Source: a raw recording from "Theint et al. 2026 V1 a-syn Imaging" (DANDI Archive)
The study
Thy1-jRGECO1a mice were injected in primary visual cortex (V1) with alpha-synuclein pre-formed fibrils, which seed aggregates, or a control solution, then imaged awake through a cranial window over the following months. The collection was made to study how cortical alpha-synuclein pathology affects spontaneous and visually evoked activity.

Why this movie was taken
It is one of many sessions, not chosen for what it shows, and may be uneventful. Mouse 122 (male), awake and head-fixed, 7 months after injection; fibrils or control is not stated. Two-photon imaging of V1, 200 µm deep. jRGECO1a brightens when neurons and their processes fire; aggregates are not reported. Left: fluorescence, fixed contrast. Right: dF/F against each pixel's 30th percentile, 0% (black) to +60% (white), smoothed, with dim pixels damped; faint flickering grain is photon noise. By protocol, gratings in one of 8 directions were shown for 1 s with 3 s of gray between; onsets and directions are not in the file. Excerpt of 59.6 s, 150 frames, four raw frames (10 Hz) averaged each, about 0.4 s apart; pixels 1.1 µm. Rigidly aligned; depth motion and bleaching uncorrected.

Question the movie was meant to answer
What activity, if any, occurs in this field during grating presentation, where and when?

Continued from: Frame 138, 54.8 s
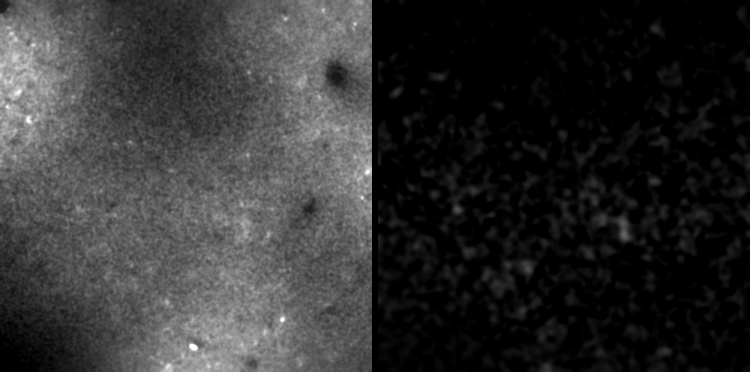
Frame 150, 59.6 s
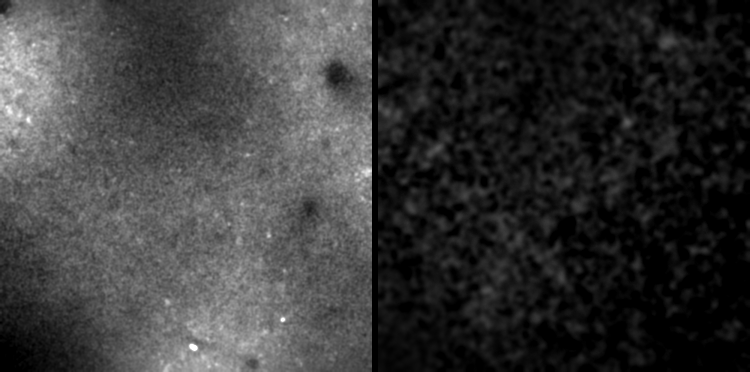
The neuropil completes one more calcium cycle and begins another. It takes up calcium across the field at 55.6-56.0 s, about 6% above quiet and strongest left and centre, has cleared by 56.4 s and is at its floor at 57.2 s. A faint signal follows, central and right at 58.0-58.4 s, before a broader rise begins at 59.2 s and is still growing when the excerpt ends at 59.6 s. Both are on the 4.0 s rhythm, so the last is probably the start of another grating response, cut off before its size can be judged. Peaks from 3.6 to 55.6 s have kept that interval with one early exception, the best evidence here for shared visual drive, though stimulus-locked movement would keep the same rhythm.

The recurring cell left of the central-right vessel responds at 56.0-56.4 s, outlasting the neuropil as it did before, and a smaller central body rises at 55.6 s and is gone by 57.2 s. Both are probably driven by the same input.

At 57.6 s, with the neuropil at its floor, a clear ring with a dark centre lights near the brightest lower punctum and fades by 58.4 s. Its surroundings do not change, so it is probably one pyramidal soma firing spontaneously between gratings.

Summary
Layer 2/3 neuropil, a felt of sensor-bearing dendrites and axons, brightens when shared input lets calcium into many fine processes, then dims as calcium is cleared. The field opened raised, fell by 0.8 s, then peaked at 3.6, 7.6, 11.6, 15.6, 19.6, 23.6, 27.6, 31.2, 35.6, 39.6, 43.6, 47.6, 51.6 and 55.6 s, 6-21% above its quiet level; a further rise was under way at 59.6 s. All but the 31.2 s peak, 0.4 s early, lie exactly 4.0 s apart. Smaller or comparable rises at 6.4, 17.6, 42.0 and 54.0 s fell off this rhythm. The felt sank 12-15% below quiet near 21.2, 28.8, 46.0 and 48.8 s. Abrupt falls are compatible with the sensor, whose half-decay in visual cortex of these mice is 110-180 ms (PMC6181368). Overall fluorescence slid by about 7% over the minute, so later peaks look weaker.

Single cells were active too. Some bodies lit repeatedly with the shared rhythm; others fired briefly between peaks, and one left-edge soma stayed raised for about 4 s (31.2-35.2 s).

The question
The movie answers fairly well when and where, without proving the cause. A field-wide neuropil response recurs every 4.0 s, as expected for 1 s gratings separated by 3 s of gray, strongest at 7.6 and 43.6 s. Compact bodies respond at the same phase but on different cycles: one left of the central-right vessel (strongest at 4.0, 12.4, 24.0, 32.4, 44.4 and 56.4 s), one near the centre (4.0, 8.0, 28.0 s), one below that vessel (8.0, 20.0, 39.6 s) and one at lower left (0.0, 31.6, 43.6, 51.6 s). Such selectivity is what direction-tuned cells would show, but directions are not in the file. Ring-shaped somata near the brightest lower punctum fired off the rhythm at 6.4, 10.8, 41.2 and 57.6 s. Without onsets the rhythm cannot prove visual drive, and stimulus-locked movement could contribute, but landmarks held their pattern at most of the rhythmic peaks. Any alpha-synuclein effect cannot be judged.

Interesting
1. The neuropil answers nearly every cycle while each cell answers only some. In mouse V1, neuropil responses to gratings were likewise more reliable than nearby somata and coherent over at least 200 µm (PMC5519560), probably because the felt pools many inputs. Confidence is good for the pattern, moderate for the cause. Aligning to grating direction would test tuning.

2. The felt drops below quiet for one to two seconds after some responses. Bright puncta dim far less and the fine pattern is kept, so a pause in ongoing activity is likelier than loss of excitation or focus. Confidence is moderate; electrical recording, or a calcium-insensitive second label, would settle it.

3. Some rises are off the 4 s rhythm. At 6.4 and 17.6 s the fine pattern also changed most, so arousal or locomotion with tissue movement is plausible. Confidence is low. Pupil size, running and gray-screen recordings would separate these, and a second label would show whether slowly varying left-edge puncta are firing or shifting in focus.

